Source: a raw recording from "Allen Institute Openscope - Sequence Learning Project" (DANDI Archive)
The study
Head-fixed mice on a running wheel passively watched three 2 s natural movie clips (A, B, C) while two-photon microscopy imaged four visual cortical areas at two depths each. Training repeated A-B-C, to ask whether neurons come to predict a learned sequence and whether several areas do so.

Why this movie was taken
One recording of many, not chosen for what it shows. Awake female mouse 677038, 113 days old, Cux2-CreERT2;Camk2a-tTA;Ai93(TITL-GCaMP6f); lateromedial visual cortex (LM), 267 µm deep, 53 min into a training session, in the random-order part after 500 A-B-C repeats. GCaMP6f in upper-layer excitatory neurons brightens when a cell fires. Left: fluorescence. Right: dF/F against each pixel's median in this clip, 0% black to +32% white. Flickering speckle is noise. 142 frames, about 0.42 s apart, each averaging 4 raw frames, so faster changes are blurred; smoothed, motion-corrected, 1.18 µm per pixel. Onsets (s), B: -1.2, 0.8, 4.8, 18.8, 24.8, 32.8, 36.9, 38.9, 42.9, 44.9; A: 2.8, 16.8, 28.8, 48.9, 52.9, 54.9; C: 6.8, 10.8, 14.8, 30.8, 34.9, 58.9; grey: 8.8, 12.8, 20.8, 22.8, 26.8, 40.9, 46.9, 50.9, 56.9. Running speed is 0 throughout.

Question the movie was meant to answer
Which cells, if any, change brightness, when, and does this relate to the clip or grey screen shown?

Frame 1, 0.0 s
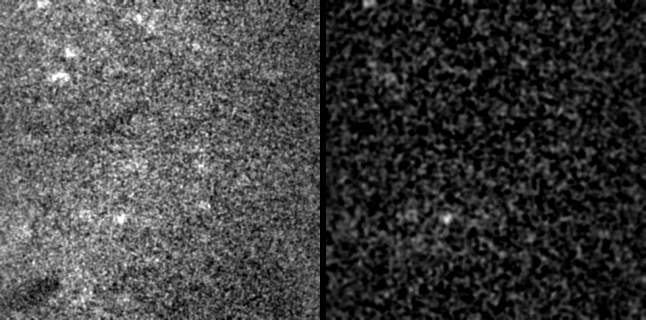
Upper-layer excitatory neurons of LM, a higher visual area, carry GCaMP6f here. When such a cell spikes, calcium enters through voltage-gated channels, binds the sensor and raises its fluorescence, which then decays over some hundreds of milliseconds as calcium is cleared. LM neurons are driven by input from V1 and thalamus and by feedback, and local inhibition generally keeps their firing sparse. After 500 A-B-C repeats, the random order tests whether a cell follows the clip itself or what the learned sequence would predict. The mouse is stationary, so running cannot explain any changes.

At this moment, 1.2 s into clip B, the population is mostly quiet. One compact, soma-sized spot stands clearly above its own median and is also bright in raw fluorescence, so this neuron has probably fired within the last second or so. A fainter neighbour and a spot at the field's edge may also be active, but both need later frames to confirm. The bright pair of cells farther away shows little dF/F, so their brightness is mainly baseline, probably from high resting calcium or sensor expression. Dark elongated gaps are probably blood vessels. One frame cannot tie the active cell to B; the immediate repeat of B at 0.8 s offers a first test.

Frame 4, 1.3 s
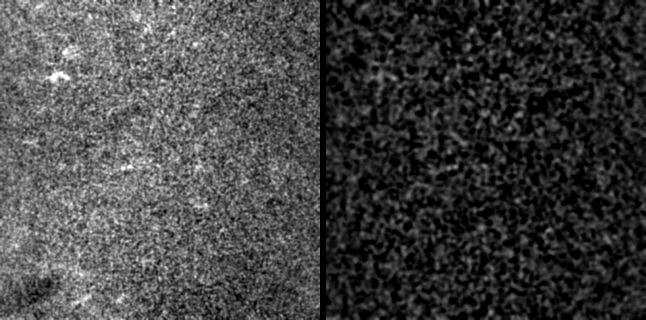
The one clearly active neuron fell silent: its soma was bright at 0.0 s but had dropped into the noise of both fluorescence and dF/F by 0.4 s, while clip B was still playing, and it has not returned. That speed fits GCaMP6f after a brief burst, once spiking stops and pumps and buffers lower calcium, although with only one bright frame, slight tissue movement cannot be excluded. Neither the fainter neighbour nor the edge spot persists, so neither is confirmed as active.

The second B began at 0.8 s without any clear soma-sized response so far. This does not yet count against a link to B, because the cell was bright about 1.2 s into the first showing, and the matching moment comes near 2.0 s. The whole field dims at 0.8 s and recovers by 1.3 s. The dark interior of the presumed vessel brightens almost as much as the tissue, so light is probably being added evenly to the image, most likely from the screen; neither firing nor brain movement would do this. The bright pair stays bright, which supports a high baseline.

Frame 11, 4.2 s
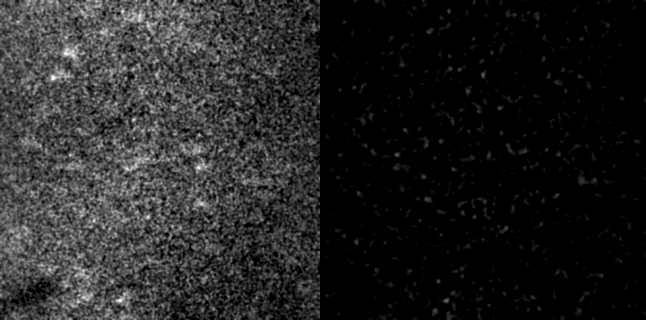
Activity passes briefly from one neuron to another while most of the population stays silent. The lower cell of the bright pair stands above its median at 1.7 and 2.1 s and is lost by 2.5 s, as expected if a short burst lets calcium in and it is then cleared, so its brightness is not only baseline.

That burst falls 0.9 to 1.3 s into B, but one showing cannot establish tuning. A faint, smeared streak near the field's centre at 1.7 s barely exceeds noise. The cell active at 0.0 s does not clearly return at the matching moment near 2.0 s, so its link to B weakens.

At 2.5 s, late in B, a mid-field cell and a spot beside the presumed vessel brighten. The spot is gone by 2.9 s, but the mid-field cell stays bright then, just after A begins, weakens at 3.4 s and peaks again at 3.8 s, 1.0 s into A. Its firing spans the change of clip, so it is probably not selective for B. By 4.2 s it has fallen. The field dims late in B and again late in A; this screen-locked change lowers the displayed dF/F everywhere, but the cells' rises and falls hold against their own surroundings.

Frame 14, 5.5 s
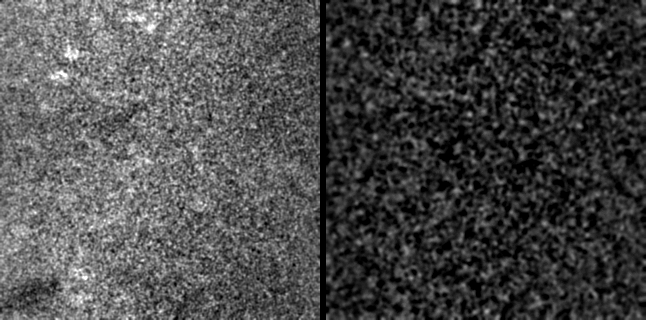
No neuron gives a convincing response as A ends and B begins at 4.8 s, so firing in the imaged cells stays too sparse or weak to detect. By chance, A then B repeats the trained order, so B is both shown and predictable here, yet it recruits no visible group of cells in its first 0.7 s. The lower cell of the pair is bright at 5.5 s, but so is its partner and neither stands out in dF/F. Its earlier burst came 0.9 to 1.3 s into B, so the fair test is at about 5.7 to 6.1 s.

The whole field is dimmest at 4.6 s, late in A, then brightens through 5.5 s, as it did early in the previous B. The vessel interior brightens nearly as much as the tissue, so screen light reaching the detector explains this better than neuropil (the mesh of axons and dendrites) or a focus shift. The mid-field cell is only marginally above its surroundings at 5.0 s and is lost at 5.5 s, so it probably does not fire strongly in this B.

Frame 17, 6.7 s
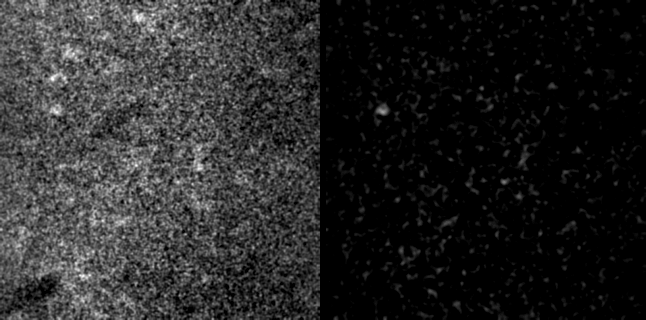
One neuron near the bright pair becomes active at the very end of B. Its soma is not distinct at 6.3 s but stands well above its median at 6.7 s, in both fluorescence and dF/F, as expected if a burst of spikes has just let calcium in. C starts at 6.8 s, so a response to C is unlikely unless frame averaging reaches past the onset. Late-B drive, spontaneous firing or anticipation of C, the trained next clip, all remain possible.

The lower cell of the pair fails its test: it stays bright but does not stand out in dF/F at 5.9 s, so its link to B weakens. A faint soma-sized rise elsewhere at 5.9 s does not persist.

The field dims abruptly at 6.7 s, by the same amount inside the presumed vessel as in tissue, as expected if screen light falls late in the clip. The new signal rises against that loss of background, so it is real local brightening and probably firing; the next frames should show whether it decays like calcium.

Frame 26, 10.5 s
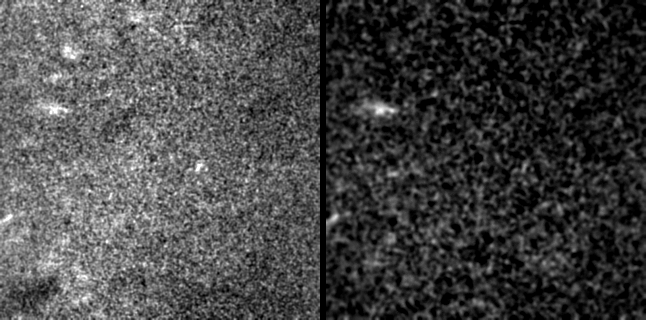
Three neurons fire in turn while most of the population stays silent. At 7.1 s, 0.3 s into C, a soma just beyond the upper cell of the bright pair rises sharply and is nearly gone by 7.6 s; it may be an early response to C, but one event cannot show tuning. A far-side spot at 7.6 s barely exceeds noise. At 8.4 s, 1.6 s into C, a different soma on the pair's side of the field brightens strongly and is nearly lost by 8.8 s. Both fit brief bursts followed by calcium clearance; the matching moments in the next C are near 11.1 and 12.4 s.

The neuron near the bright pair, silent since 7.1 s, fires again at 10.5 s, late in the grey screen. It has now brightened once against a dim field and once against a brighter one, which favours real firing. Late B is therefore not necessary for its activity. Both events come just before C (6.8 and 10.8 s), but in random order the mouse cannot know C is next, so spontaneous firing is the simpler explanation. A spot at the field's edge also brightens at 10.5 s, but it and the returning cell look smeared, so tissue movement may contribute.

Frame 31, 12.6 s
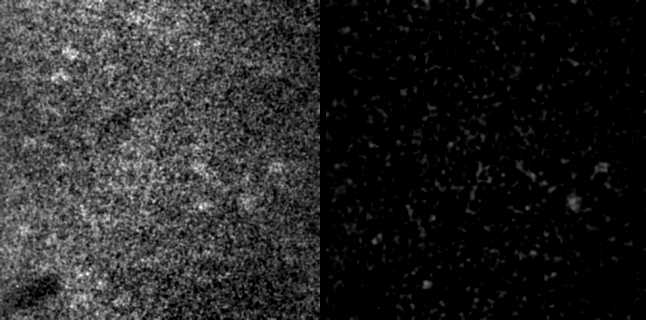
One neuron completes a calcium transient early in C, and another fires late in the clip. The cell near the bright pair is still bright and more compact at 10.9 s, fades by 11.3 s and is lost by 11.8 s, as expected if spiking stops and calcium is cleared. Its rise at 10.5 s preceded C, so C did not start this burst. The edge spot is gone by 10.9 s, so the smearing there was probably brief tissue movement. A small spot near the presumed vessel lasts only the 10.9 s frame and remains unconfirmed. The cells that fired 0.3 and 1.6 s into the previous C do not return at those moments, so neither is a reliable C responder.

At 12.2 s, 1.4 s into C, a soma on the far side of the field rises in both fluorescence and dF/F, then weakens by 12.6 s. It lies about 250 µm from the cell active at 8.4 s, so it is a different neuron; its own site rose only faintly 0.8 s into the previous C. A neighbour is visible at 12.6 s. The field dims by then, as it does late in clips, but the first soma also fell relative to its surroundings, so calcium clearance explains most of its decline.

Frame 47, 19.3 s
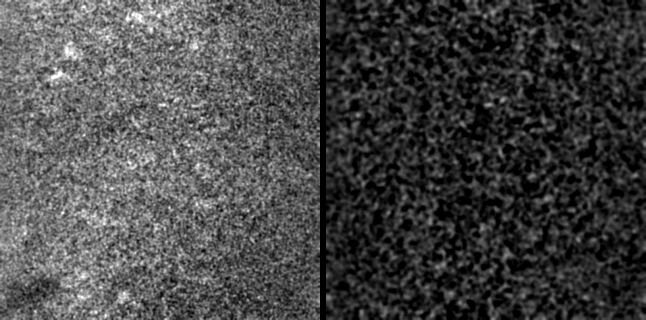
Single neurons fire around the C and A showings, without any coordinated population response. The brighter far-side soma returns at 15.6 s, 0.8 s into C, after a strong rise 1.4 s into the previous C and a marginal one 0.8 s into the C before that. Three successive Cs make it a candidate C-driven cell, though with variable timing. Its neighbour is still faintly visible at 13.4 s, in grey, and fades by 13.9 s as calcium is cleared.

An edge cell brightens at 16.0 s, 1.2 s into C, and another far-side soma near the change from C to A at 16.8 s. At 17.2 s, 0.4 s into A, a soma on the pair's level but farther across the field stands above its surroundings in fluorescence and dF/F, and is nearly lost by 17.7 s. This fits a short burst, but one appearance cannot show tuning. The next A starts at 28.8 s, making about 29.2 s the test.

B at 18.8 s follows A, as trained, yet no soma clearly responds by 19.3 s. The field brightens by nearly the same amount in vessel and tissue, so added screen light explains it better than a focus shift or neuropil.

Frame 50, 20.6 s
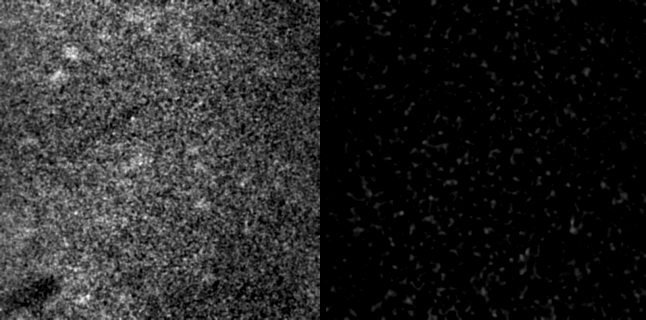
LM's imaged neurons stay without a detectable response through nearly all of this B showing, so B following A, as trained, still recruits no visible group. Sparse spikes would be missed: in layer 2/3 neurons of the same kind of GCaMP6f mouse, isolated single spikes are often undetected under population-imaging conditions (PMC8060029).

Three cells fail a repeat test. The lower cell of the bright pair does not rise in dF/F at 19.8 or 20.2 s, 1.0 and 1.4 s into B, so its early burst was probably not a reliable B response. The neuron active at 0.0 s, 1.2 s into B, also stays silent. The neuron near the pair, which fired at the end of B at 6.7 s, does not return at 20.6 s, weakening a late-B link.

The field dims abruptly by 20.6 s, just before grey, about as much inside the presumed vessel as in the tissue. Light from the screen falling late in the clip explains that, whereas calcium in neuropil would not change the vessel's interior. The vessel looks sharper only because less light is added over it, so a shift in depth is not needed.

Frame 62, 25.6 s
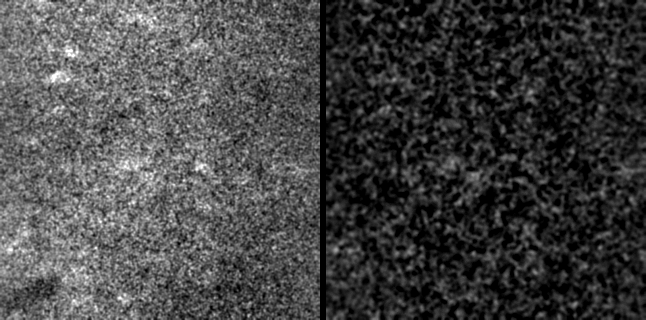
Several LM neurons fire close together during grey, the clearest shared activity so far. The mid-field cell starts at 23.1 to 23.5 s, soon after the second consecutive grey period begins. By 24.0 s the neuron near the bright pair, a third soma below and beyond the mid-field cell and a fainter fourth on the far side stand out in fluorescence and dF/F. The near-pair neuron peaks at 24.8 s while the third fades, the mid-field cell weakens and the far-side soma stays up. These separate time courses fit individual calcium transients better than a focus shift. The stronger cells stay up for 1 to 2 s, longer than the brief flares before, so they probably fired repeatedly.

B starts only at 24.8 s, so it cannot have triggered the event. Spontaneous network activity, perhaps through shared input or an arousal change, is probable. The near-pair neuron, at the same site as at 6.7 and 10.5 s, is still bright 0.4 s into B, and its firing before B weakens any link to C.

By 25.6 s, 0.8 s into B, the dF/F signals are largely gone, consistent with calcium clearance, and B recruits no clear soma.

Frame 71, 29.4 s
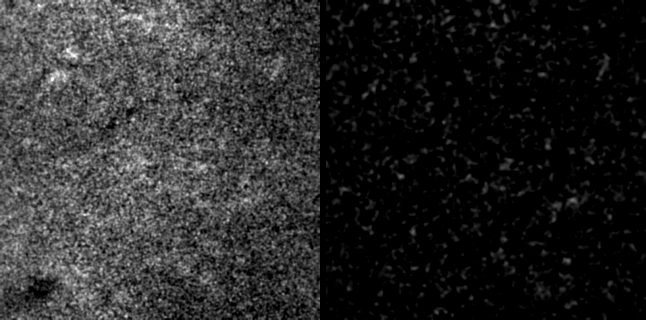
The mid-field neuron probably fires again in grey: at 28.2 s, 1.4 s after grey onset, its soma brightens in raw fluorescence and dF/F. By 28.6 s its dF/F signal is lost, before A starts at 28.8 s, so A cannot explain the burst or its decline. The rapid fall fits a brief burst followed by calcium clearance, although the sideways-spread dF/F suggests that tissue movement contributes. Its previous firing in grey had begun earlier after the screen change, within about 0.7 s, so a fixed response to grey is not favoured over spontaneous firing; about 42.2 s offers another test.

B again recruits no clear group. The lower cell of the bright pair is visible but lacks a distinct dF/F rise at 26.1 s, another failed repeat. An edge spot beyond the pair rises at 26.5 s, 1.7 s into B, and is gone by 26.9 s.

At 29.0 and 29.4 s, just into A, only faint spots appear, and the cell that fired 0.4 s into the previous A does not return, so a reliable A response is not supported. The field dims from 29.0 to 29.4 s, as early in previous A showings, so this is more likely screen light than tissue shifting in depth.

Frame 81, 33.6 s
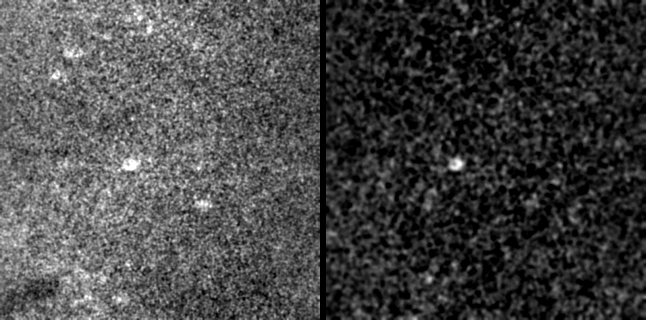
LM neurons fire one after another through A, C and B. At 30.3 s, 1.5 s into A, a soma on the bright pair's side stands out strongly; it is weaker by 30.7 s and gone by 31.5 s, as expected for a burst followed by calcium clearance. It sits where a soma fired at 8.4 s, 1.6 s into C, so this cell is not selective for A. The site active at 0.0 s, in B, also rises weakly at 30.3 s.

At 31.1 s, 0.3 s into C, the soma beyond the upper cell of the pair flares, at the same place and the same delay as at 7.1 s. It missed the two Cs between, so a C response would be unreliable. Another soma on that side is bright in the same frame only. At 31.5 s, 0.7 s into C, a neighbour of the mid-field cell fires and stays raised until 33.6 s, which suggests further spiking rather than one burst.

At 33.6 s, 0.8 s into B, a central soma rises with a slightly darker middle, probably cytoplasmic GCaMP6f around a sensor-poor nucleus.

This order, A-C-B, breaks the trained sequence, yet no large group responds. Repeats for the 31.5, 33.6 and 30.3 s events fall near 35.6 s (C), 37.7 s (B) and 50.4 s (A).

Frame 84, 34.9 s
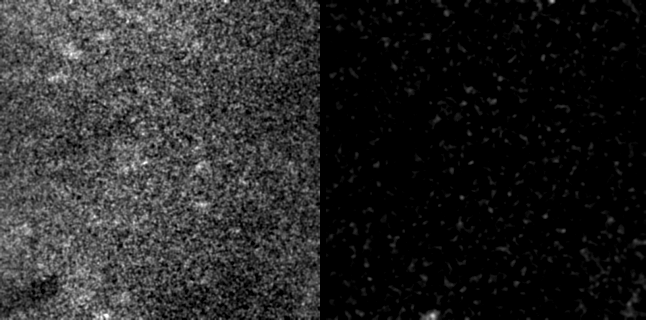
The central LM neuron ends its burst while B is still playing. Its soma has faded by 34.0 s, 1.2 s into B, and is gone by 34.5 s, as expected once spiking stops and calcium is cleared. The fall is seen against its immediate surroundings, so neither field dimming nor a focus change is needed to explain it. The neighbour of the mid-field cell, raised since 31.5 s, also drops to its usual level by 34.0 s. The central cell's test is the B repeat near 37.7 s.

At 34.9 s a soma-sized spot at the field's edge rises in fluorescence and dF/F against a very dim field, which suggests firing. C is only just starting, so late B, spontaneous activity or anticipation of the trained B-to-C step are all open; edge movement is also possible.

The field dims from 34.5 s, as it did late in the B showings ending at 2.8, 6.8 and 20.8 s. This recurrence, and the similar change inside the presumed vessel, make screen light reaching the detector the likely cause, with little room for shared neuropil activity.

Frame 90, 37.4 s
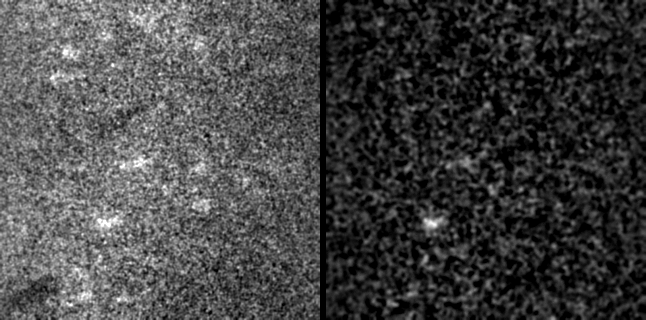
Two LM neurons are probably active together during C, and a different one fires as B begins. A soma beyond the mid-field region, toward the far edge, rises in fluorescence and dF/F at 35.7 s, 0.8 s into C. It stays bright at 36.1 s as the field dims and falls by 36.6 s, which fits a burst followed by calcium clearance. It is not the cell that fired 0.7 s into the previous C. That cell, the neighbour of the mid-field neuron, fires again itself from 35.3 to 36.1 s, 0.4 to 1.2 s into C. It has now responded in two successive Cs, but it stayed silent in the earlier ones and remained raised into the last B, so a C link is only a possibility.

At 37.4 s, 0.5 s into B, another soma rises strongly, and a fainter, sideways-smeared spot appears close to the central cell's site. This is slightly before the central cell's test near 37.7 s, so that test stays open.

The edge spot is gone by 35.3 s. The field dims late in C as well, so the screen-locked dimming is not specific to B.

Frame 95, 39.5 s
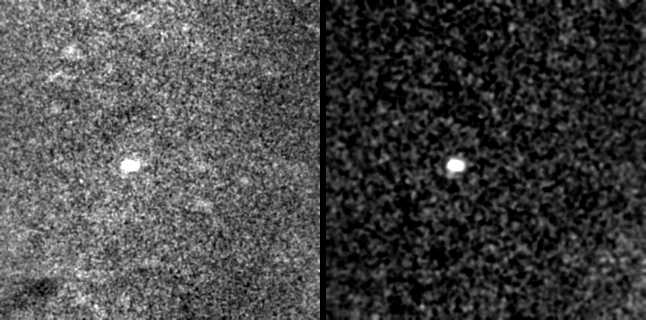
One LM neuron fires its strongest burst so far, early in the second of two consecutive B showings. Its soma goes from indistinct at 39.1 s to saturating the dF/F scale at 39.5 s, 0.6 s into B, as expected when many spikes let calcium in quickly. The same site rose clearly at 37.8 s, 0.9 s into the previous B, and faded by 38.2 s. It matches, within a few micrometres, the central cell seen 0.8 s into B at 33.6 s. This neuron has now responded in three successive B showings, the best case yet for a stimulus link. Earlier Bs gave at most a faint smear near this site, at 1.7 s, so the response is unreliable or has grown recently. About 43.5 to 43.8 s and 45.5 to 45.8 s are the next tests.

The neuron bright at 37.4 s is gone by 37.8 s and does not return at the matching moment, 39.5 s, so it fails its repeat. The edge spot beyond the pair that rose 1.7 s into B at 26.5 s rises again at 38.7 s, 1.8 s into B.

The field dims at 38.7 and 39.1 s, across the B-to-B change, then recovers, as near 0.8 s, which again fits screen light.

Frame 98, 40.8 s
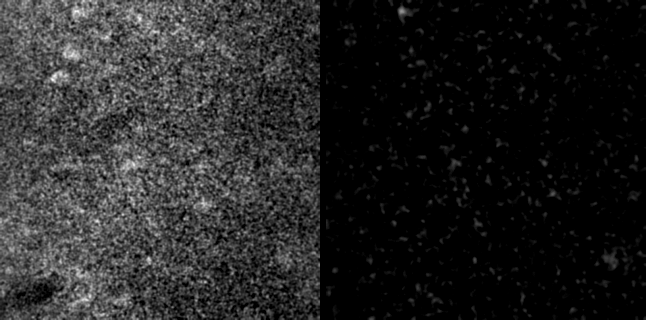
The strongly active central neuron stops firing and clears its calcium while B is still playing. Its soma is still almost as bright at 39.9 s, 1.0 s into B, as at its 39.5 s peak, is smaller and weaker at 40.3 s, and is only faintly raised at 40.8 s. It was already falling at 40.3 s, before the field dims late in B, and the fall is seen against its own surroundings, so calcium clearance explains the loss better than the cell leaving focus. If B drives this cell, it does so early in the clip, not throughout it.

A broad patch far from this cell rises in dF/F at 40.3 s and lingers weakly at 40.8 s. It is larger and more diffuse than a soma, so neuropil or an out-of-focus cell is likelier. At 40.8 s the edge spot beyond the pair rises despite the dim field, at the place where it rose at 38.7 s and 26.5 s. All three fall 1.7 to 1.9 s into B, which suggests a cell driven late in the clip in some showings, although edge movement remains possible.

Dimming late in B recurs, again consistent with screen light.

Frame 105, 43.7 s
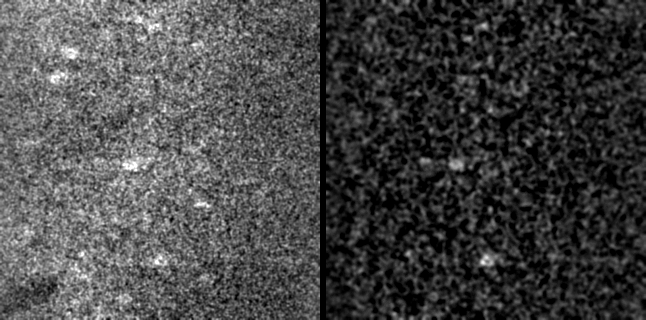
Two LM neurons begin firing together early in B, after a largely silent grey period. By 43.7 s, 0.8 s into B, the central neuron and a soma between it and the field's far edge stand out in both fluorescence and dF/F, though neither was distinct at 43.3 s. Such a rapid local rise fits spikes letting calcium in. The whole field also brightens from 43.3 s, but these somata rise above that shared change.

The central neuron sits at the site active at 33.6, 37.8 and 39.5 s, so it passes its test: this is its fourth successive B, each rise coming 0.6 to 0.9 s into the clip, and it was silent in the grey and C periods between them. Its early-B link is strengthened; 45.5 to 45.8 s is the next test. The second soma lies about 15 µm from the one that fired in C at 35.7 s, while the bright landmarks hold still, so it is probably a neighbour.

The mid-field neuron shows no dF/F rise at 42.0 or 42.9 s, weakening a fixed link to grey, although a very brief burst between could be missed.

The edge spot fades and the broad patch vanishes by 41.2 to 41.6 s. The vessel interior brightens as much as the tissue at 43.3 to 43.7 s, so the field change is probably screen light.

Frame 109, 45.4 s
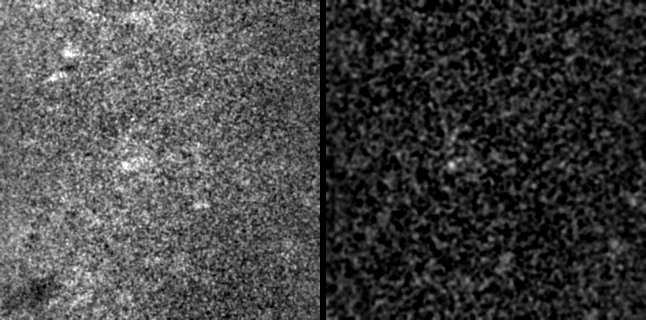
Both LM neurons active early in B stop firing and clear their calcium mid-clip, and the central one starts again as B repeats. At 44.1 s, 1.2 s into B, the central soma is lost and the other is weaker, before the field dims at 44.6 s, so calcium clearance rather than dimming explains the falls.

By 45.0 s, as the new B begins, the central cell is silent; at 45.4 s, 0.5 s into this B, it stands out again with a modest dF/F rise. This is its fifth successive B showing, at nearly the same delay, and it rose and fell separately in each. Repeated drive by an early part of the clip explains this better than one long active spell. The outlines of the bright pair are distorted at 45.4 s, so slight tissue movement may blur the soma.

The other soma does not return by 45.4 s, so its early-B firing is so far a single event. Dimming across the B-to-B change recurs, by the same amount in vessel and tissue, again consistent with screen light.

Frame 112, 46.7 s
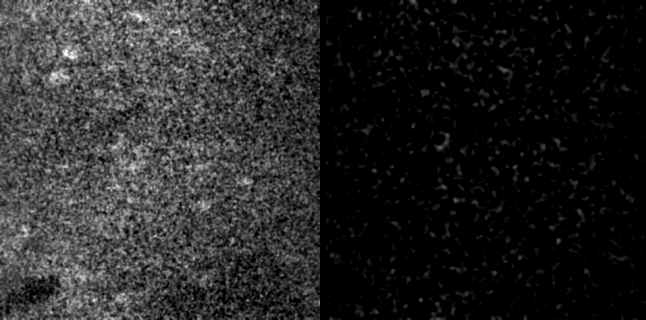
The central LM neuron completes another brief burst early in B, and so passes its test. Its soma brightens from 45.4 s to a peak at 45.8 s, 0.9 s into B, then falls near the noise by 46.2 s. The field is still bright at 46.2 s, so calcium clearance explains the fall. This is the same neuron that fired at 33.6, 37.8, 39.5 and 43.7 s: it has been active 0.5 to 0.9 s into each of the last five Bs, and not in the C or grey showings between. That favours a B-driven response. It gave no clear rise in the first few Bs, so the drive may depend on brain state or may have strengthened; five showings in one stretch cannot separate these from chance timing completely.

The second soma, active early in the previous B, does not return at 45.8 s, so its link to B weakens. A faint spot elsewhere at 45.8 s does not persist.

The abrupt dimming at 46.7 s, just before grey, recurs late in B and is shared by the vessel interior, as expected for screen light. The edge spot that rose late in three Bs is silent this time.

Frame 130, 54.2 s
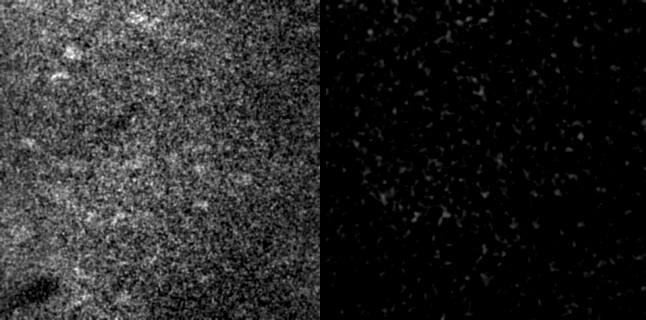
LM firing stays sparse and scattered, and neither of these A showings recruits a visible group. At 49.2 s, 0.3 s into A, a compact spot briefly rises in fluorescence and dF/F; it is lost by 50.4 s and could be part of a soma, a process or movement.

The A test at 50.4 s gives only weak rises: one beside the bright pair, and one at the site of the strong 30.3 s cell. That second rise is barely above noise and has no clear counterpart at 54.2 s, 1.3 s into the next A; since this cell also fired in C, an A link is unlikely.

The strongest event falls in grey: at 51.7 s an edge cell probably bursts, well above its median, and decays to near noise by 53.0 s, although edge movement may contribute. The lower cell of the bright pair also brightens in grey, at 52.5 s. At 53.4 to 53.8 s, 0.5 to 0.9 s into A, a different soma near that edge fires clearly and falls by 54.2 s, as expected for a short burst. It gave at most a marginal rise in the previous A; about 55.4 to 55.8 s is its next test.

The field is bright just after both A onsets and dim late in both, extending the screen-locked pattern to A.

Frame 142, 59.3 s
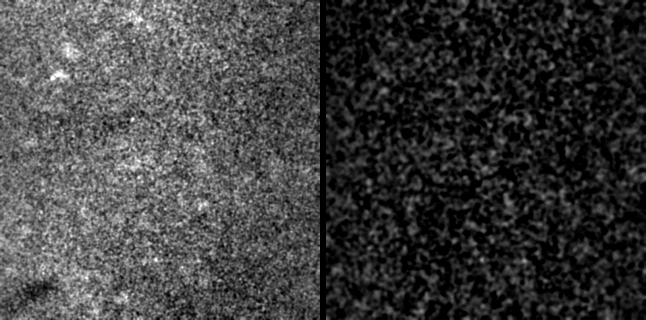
An edge neuron repeats its response as A is shown again. The soma near the edge beyond the bright pair brightens at 55.5 s, 0.6 s into A, stays up at 55.9 s and is gone by 56.7 s, as expected if calcium is cleared after firing. It fired 0.5 to 0.9 s into the previous A as well, so it passes its test. It was not clearly active in earlier As, so an A link is a candidate, not proof. Another soma, near the opposite edge, rises only at 55.9 s and is lost by 56.3 s; it did not fire in the previous A.

A narrow streak at 55.1 s, gone by 55.5 s, could be a process or movement. The strong 30.3 s cell does not return in this A. The mid-field neuron shows no distinct dF/F rise at 58.4 s, 1.5 s into grey, further weakening its grey link. C at 58.9 s recruits no clear soma by 59.3 s.

The field again brightens after A begins and dims late in it, as expected for screen light. Overall, this minute shows sparse, brief firing, one neuron with repeated early-B responses and weaker candidates for other clips, but no clear evidence of sequence prediction.

